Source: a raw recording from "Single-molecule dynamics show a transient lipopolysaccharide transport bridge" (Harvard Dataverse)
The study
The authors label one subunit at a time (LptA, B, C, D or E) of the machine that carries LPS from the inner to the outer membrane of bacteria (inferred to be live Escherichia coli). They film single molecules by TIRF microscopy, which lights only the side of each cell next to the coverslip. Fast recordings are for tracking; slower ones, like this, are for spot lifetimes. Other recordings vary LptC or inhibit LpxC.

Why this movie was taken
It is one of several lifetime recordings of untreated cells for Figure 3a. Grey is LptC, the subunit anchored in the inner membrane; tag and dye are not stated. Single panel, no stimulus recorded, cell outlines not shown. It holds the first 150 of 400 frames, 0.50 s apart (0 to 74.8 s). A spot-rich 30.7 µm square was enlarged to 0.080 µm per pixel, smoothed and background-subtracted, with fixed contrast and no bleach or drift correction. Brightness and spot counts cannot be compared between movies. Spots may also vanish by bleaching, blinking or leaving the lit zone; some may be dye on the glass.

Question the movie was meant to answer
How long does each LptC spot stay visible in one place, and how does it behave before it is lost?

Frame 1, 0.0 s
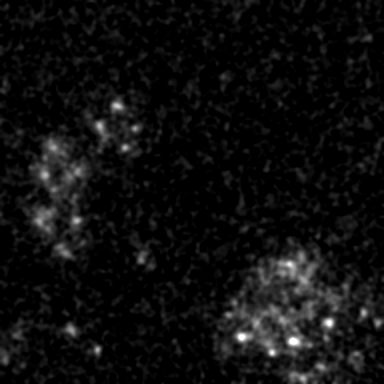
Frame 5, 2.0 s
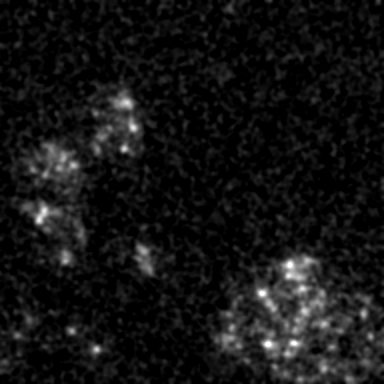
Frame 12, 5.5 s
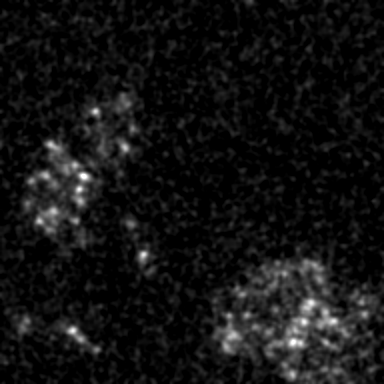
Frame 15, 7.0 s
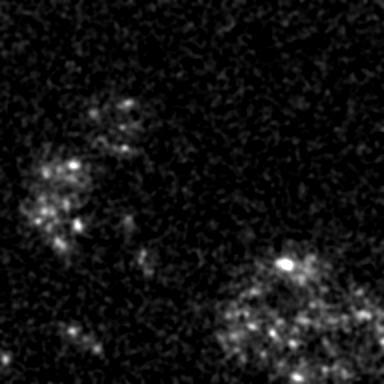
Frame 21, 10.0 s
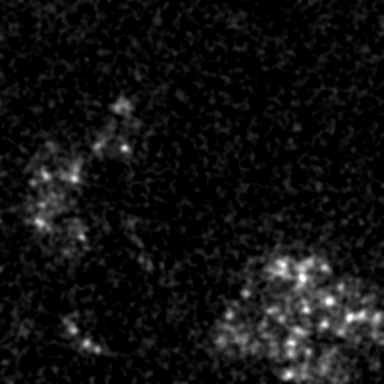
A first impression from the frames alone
One free-edge LptC site is used more often than the three visits already noted. Seen: besides 0-4.5, 37.6-42 and 72.8-74.8 s, compact LptC signal lies within roughly 0.3 to 0.4 µm of this place at 7.0 s (very bright), 19.6, 34.1 and 70.3 s. That is about seven appearances over 75 s, with dark gaps of up to tens of seconds. Inference: a lasting outer-membrane partner, such as LptDE with LptA, may keep a landing place to which different LptC molecules return. Blinking of one held LptC could explain short gaps, but widely varying brightness and long gaps fit it less well. Haze here is dense, so chance coincidence must be tested.

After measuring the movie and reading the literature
LptC spots recur near one cell edge
At one 0.3-micrometre zone at a bacterial patch edge, bright LptC spots settled three or four times in 75 seconds, but not at one exact point and, by a like-for-like test, only marginally more often than cell geometry would give.

The tests that would decide this could not be run: no LptD channel, no immobile-dye control and no dye identity are available. The chance test that could be run came out marginal.

LptC sits in the inner membrane and must join partners reaching to the outer membrane to pass on LPS. If an outer partner stays put, successive LptC molecules might be held at one place. The first reader proposed this from about seven appearances at one edge of the largest patch.

Three or four of those seven are sustained visits: 0-5, 32-36, 38-42 and 71-75 s. The middle two are 2 s apart and may be one blinking molecule. The 70.3 s appearance is short and runs into the last. The 19.6 s event lies 0.2 µm off, and the bright 7.0 s object is ambiguous, lying mostly to the left and moving. Since a peak lies within 0.35 µm in 40% of frames, single sightings mean little.

The visits do not share one point. Fitted centres span 0.2-0.3 µm, while four of five held spots wander by at most 0.07 µm; a fifth, crowded one wandered 0.16 µm. Crowding therefore weakens this argument. Fitted brightness varies 1.7-fold and cannot separate one molecule from several.

The zone is busy. It ranks first in the movie for repeated short holds, in the top 0.6-9% of patch positions depending on threshold, and no sustained event falls in the ring just outside it. But it is also at the 98th-99th percentile for short-lived LptC events, as a cell end might be. When sustained events follow that density and are scored identically, 4-17% of simulations contain an equally revisited place.

Similar places occur in 4 of 5 other movies. They exceed the same null in two of three other LptC movies, and not in the third. In the two LptB movies the >5 s revisits do not exceed it. That hint was exploratory, the recordings differ in label density and drift, and dark states longer than 5 s would give it too.

Best reading: ordinary transient holds in an LptC-rich cell end, one split by a blink (about 60%). A lasting acceptor island is possible (about 20%). The nearest opened paper reports LptD islands and immobile outer-membrane components (PMC11912417) but not LptC returns. Blinking of one molecule throughout is unlikely, though long dark states exist for some labels.

The source record does not mention re-use; its paper could not be opened. What is seen is recurrence at one zone of one movie; cause and partner are untested.

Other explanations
1. Lasting outer-membrane acceptor (LptDE with LptA) re-used by different LptC molecules, about 20%. For: >5 s revisits exceed the null in LptC other2 and other4; sub-cell co-location exceeds smoothed nulls (140 pairs against 39-51) and persists at 40-75 s lags; LptD reported clustered, OMPs and LPS immobile (PMC11912417). Against: LptC other3 shows none and this site is marginal; centres differ by up to 0.3 µm; LptD is not imaged. An island of several acceptors would tolerate the scatter but is untested.

2. One held LptC blinking throughout, about 7%; for the 65-72/76-85 pair alone about 60% (2 s gap, centres about 0.1 µm apart). Long off-time tails exist (PS-CFP2: 8% of off-times ran 200 to about 9000 frames; PA-JF549 was shorter). Against: first and last visits lie 0.15-0.3 µm away. The dye here is unknown, so off-times cannot be matched.

3. Overlapping cells or closer glass contact in a dense patch, about 10%. Fits the high mean brightness; no outlines.

4. Dye on glass, drift, display or frame fault, <3%. Drift <=0.7 px, saturation 0.03%, no repeated frames. Enlargement, smoothing and crowding could shift centres (spot D 0.16 µm) but not make plateaus of 3-5 s. The excerpt ends at 74.8 s, during the last visit, so its length and any later visits are unknown.

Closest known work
Nearest opened: PMC11912417 (passages). Same: E. coli; LptD in randomly distributed outer-membrane islands; LPS and OMPs immobile. Differs: no LptC dynamics. Left as new: only whether LptC returns to such places, which is not established here.
- PMC10842706 (source; tried, not openable): transient Lpt bridge from these recordings; whether it treats repeat visits is unknown.
- PMC7536177 (opened, passages): fluorophore blinking over seconds creates false clustering. Differs: in vitro, other labels.
- PMC8727689 (opened, passages): LPS needed for Lpt complex stability, in bulk.
- PMC13742822 (only the abstract available): structure of the LptC-LptH junction.
Ten searches found no paper on repeated LptC landing at one place.

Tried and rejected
- Seven appearances: reduced to 3-4 sustained plus one short.
- My own first claims, now corrected: 'four visits in under 1% of simulations' was not like for like (a check against 26), and 'similar brightness' fails on fitted amplitudes (138-231).
- Free-width fits failed for frames 14-15, 40-41 and 76-80; redone at fixed width for frame 15 and 76-80.
- Smoothed-density nulls alone reject chance in most movies but blur cell ends and include blinks.
- Near-versus-annulus ratios are raised in all movies, but the annulus crosses cell borders.
- Drift, saturation, repeated frames: excluded as the cause.
- A check printed nothing and a check failed; both rerun.

